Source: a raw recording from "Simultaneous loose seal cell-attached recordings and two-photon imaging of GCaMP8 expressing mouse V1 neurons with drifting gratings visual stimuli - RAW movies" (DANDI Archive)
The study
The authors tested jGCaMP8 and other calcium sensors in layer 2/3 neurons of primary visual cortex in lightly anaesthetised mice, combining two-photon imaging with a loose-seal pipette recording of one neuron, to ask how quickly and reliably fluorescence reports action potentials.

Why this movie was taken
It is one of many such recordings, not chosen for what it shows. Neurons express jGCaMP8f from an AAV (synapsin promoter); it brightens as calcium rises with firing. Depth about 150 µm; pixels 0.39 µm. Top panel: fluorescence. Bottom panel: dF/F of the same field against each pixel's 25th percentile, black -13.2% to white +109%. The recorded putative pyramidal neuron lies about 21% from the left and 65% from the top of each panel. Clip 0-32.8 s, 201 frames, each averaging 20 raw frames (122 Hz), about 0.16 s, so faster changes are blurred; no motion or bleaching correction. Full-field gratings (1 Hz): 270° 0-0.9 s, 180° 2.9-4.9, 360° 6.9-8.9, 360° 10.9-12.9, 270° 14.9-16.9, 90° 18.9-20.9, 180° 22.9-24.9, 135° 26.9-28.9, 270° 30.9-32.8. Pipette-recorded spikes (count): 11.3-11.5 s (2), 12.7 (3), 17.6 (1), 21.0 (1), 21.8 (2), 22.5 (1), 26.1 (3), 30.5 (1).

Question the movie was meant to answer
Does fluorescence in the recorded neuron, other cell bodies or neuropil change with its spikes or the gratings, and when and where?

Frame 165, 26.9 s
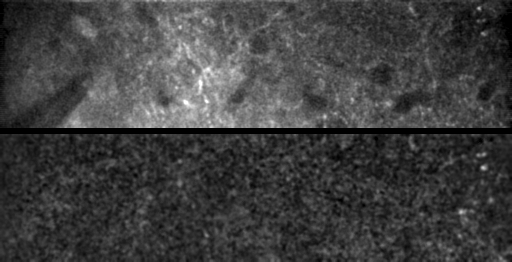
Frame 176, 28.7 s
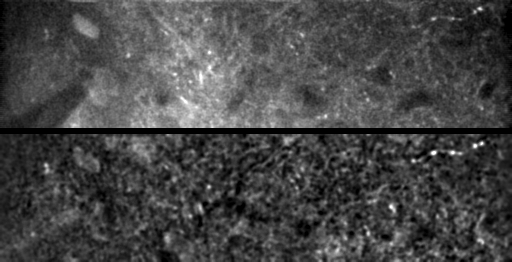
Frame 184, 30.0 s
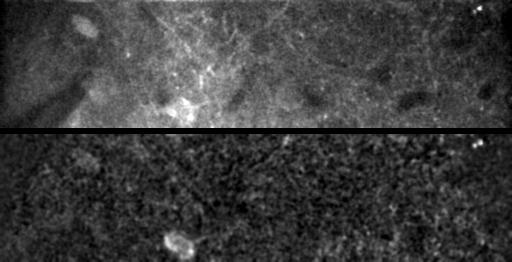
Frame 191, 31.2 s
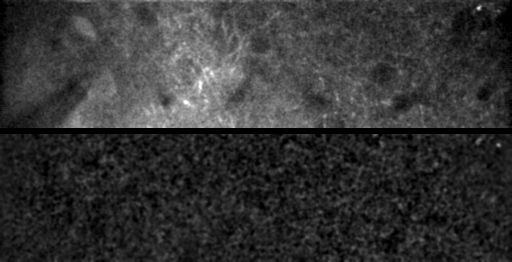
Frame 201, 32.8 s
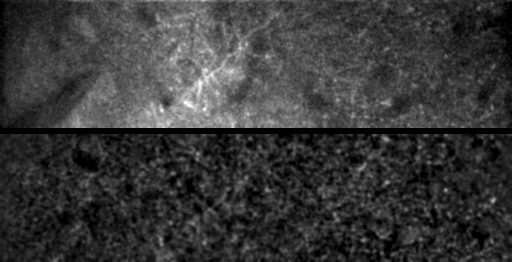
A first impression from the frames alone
The thread exposed at 28.7 s appears to be the link between the beads seen earlier, supporting one axon across the field. Seen: at 28.7 s a continuous string of beads passes through the bead position beside the far-edge structure at 1.8, 6.4 and 14.1 s, and ends in a bright pair where the single far-edge blob was. The same distant spots, more than 130 µm away, are lit in the earlier events and jump again here. The tissue had shifted in depth by then. Inference: the shift brought the connecting shaft of the set A axon into focus while it was active, so the 'new' neurite and the old beads are probably one fibre. The blob may be two adjacent varicosities resolved by the new focal plane. Whether the spots near the somata lie on the same fibre is still a guess.

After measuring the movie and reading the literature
Beads seen earlier share one thin fibre
Three beads in the bright row at 28.7 s lie on one thin fibre that was already faintly visible earlier, and two spots about 138 and 169 µm away brightened in all five of its events, which may mean one branching axon although no fibre joining them is visible.

What cannot be settled comes first: there is no structural stack and no 122 Hz data, so one axon across the whole field is unproven.

At about 28.2 s a string of bright beads appears along the upper right edge. The first reader proposed that a depth shift exposed the fibre joining beads seen earlier. The tissue does seem to have moved in depth: similarity to the opening image falls from 0.91 to 0.63 and recovers, with less than a pixel of sideways movement. Three beads, at 474, 460 and 452 px, sit within about 0.4 µm of where they sat before. The thread joining 474 to 460 was already there in earlier active frames, 9.5 SD above its surroundings, and absent in quiet ones. So the shift improved the view of a fibre but did not first expose it. The bright pair is not a split blob either, because its second member was separate all along beside a clipped neighbour. The bead at 433 probably belongs (4 of 5 events, two marginal, and one rise of its own). The bead at 413 does not follow the fibre (0 of 5).

Focus alone cannot explain the flash. The shift was under way by 27.7 s, but the beads jump together with two small spots 138 and 169 µm from the blob, and beads 452 and 460 decay while the shift deepens.

Those spots are the more interesting part. With onsets taken only from the three beads, both rise in 5 of 5 events with none of their own, against at most 3 of 5 by chance shifts. Correlations of 0.93 and 0.95 survive without registration or background subtraction. One cell with branches dipping in and out of the plane is the simplest inference, about 60%. Against it, four of five other movies also contain distant co-varying puncta, two of them many, with residual correlations as high as here. Eight of the ten distant peaks correlated before the shift lose the relation afterwards, which focus could explain but does not prove. Synchronised axons remain a live rival.

Averaging to 0.16 s hides any conduction delay. Clipping made the blob look single, and a local 25th-percentile baseline made the refocused beads look new. The averaging and the excerpt do not create the bead positions or the five events.

The paper (PMC10060165) analyses cell bodies and, in the passages read, reports no single V1 axon. Grouping distant spots of one axon by shared activity is standard (PMC12121936), and axial motion altering bouton brightness in V1 is documented (PMC7318612). What remains is one ordinary example, useful mainly for counting the three beads as one unit.

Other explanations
Several synchronised axons for the far spots (about 35%). For: dozens of scattered puncta co-vary in rec_15986851 (33) and rec_15986823 (46), and other movies have far residual correlations of 0.7-0.8 like those here (0.70, 0.79); nothing is traced. Against: 5 of 5 events with none unmatched, and no positive relation to the field mean (r -0.07 to -0.23 for the beads and far spots, bead 413 excepted).
Focus shift alone (under 5%). For: similarity is already slipping from 27.7 s; bead 433 stays bright until about 29.7 s and the blob rebounds at frame 182 as focus returns. Against: the jump at frames 173-174 is shared with far spots, and beads 452 and 460 decay by 28.9 s while the shift deepens.
A different fibre lying over the old beads (about 5%). Against: three beads within about 1 px and a pre-shift shaft.
A dendrite or glial process (about 5%). Against: thin and beaded, synapsin promoter; not tested.
Crosstalk from the clipped blob to the far spots (under 2%). Against: they are on other scan lines, are compact, and their surrounds follow the beads weakly (0.36 and -0.04). Bead 474 beside the blob does receive glare, but 452 and 460 give the same result.

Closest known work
PMC12121936 (opened) is nearest: parts of one axon can appear as disconnected regions far apart and are grouped by correlated activity. Same: the reasoning for the far spots. Differs: CA1 axons and a remapping-based reference grouping. Left as new: only this one example in V1, with no new principle.
PMC7318612 (opened): axial shifts of a few microns brighten or dim boutons in mouse V1. Same: the focus effect. Differs: measured against a reference volume.
PMC12488484 (opened): boutons on one corticostriatal axon share most events and also have their own. Same: beads grouped on an axon. Differs: striatum; its point is heterogeneity.
PMC5792425 (opened): bouton size plasticity in V1, not shared activity.
PMC8918919 (opened): the words searched gave no match.

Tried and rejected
A blob split by the new focus: rejected. A shaft exposed only by the shift: rejected for 474-460; for 452-433 it is largely a gain in visibility. Displaced source inside the blob at 27.2 s: centroid moves about 0.2 px, no evidence. Far-spot correlation made by registration or background subtraction: rejected, 0.93 and 0.95 without either. My earlier count of six or more shared events was wrong: five are detected. Not testable: 122 Hz onsets and structural tracing.

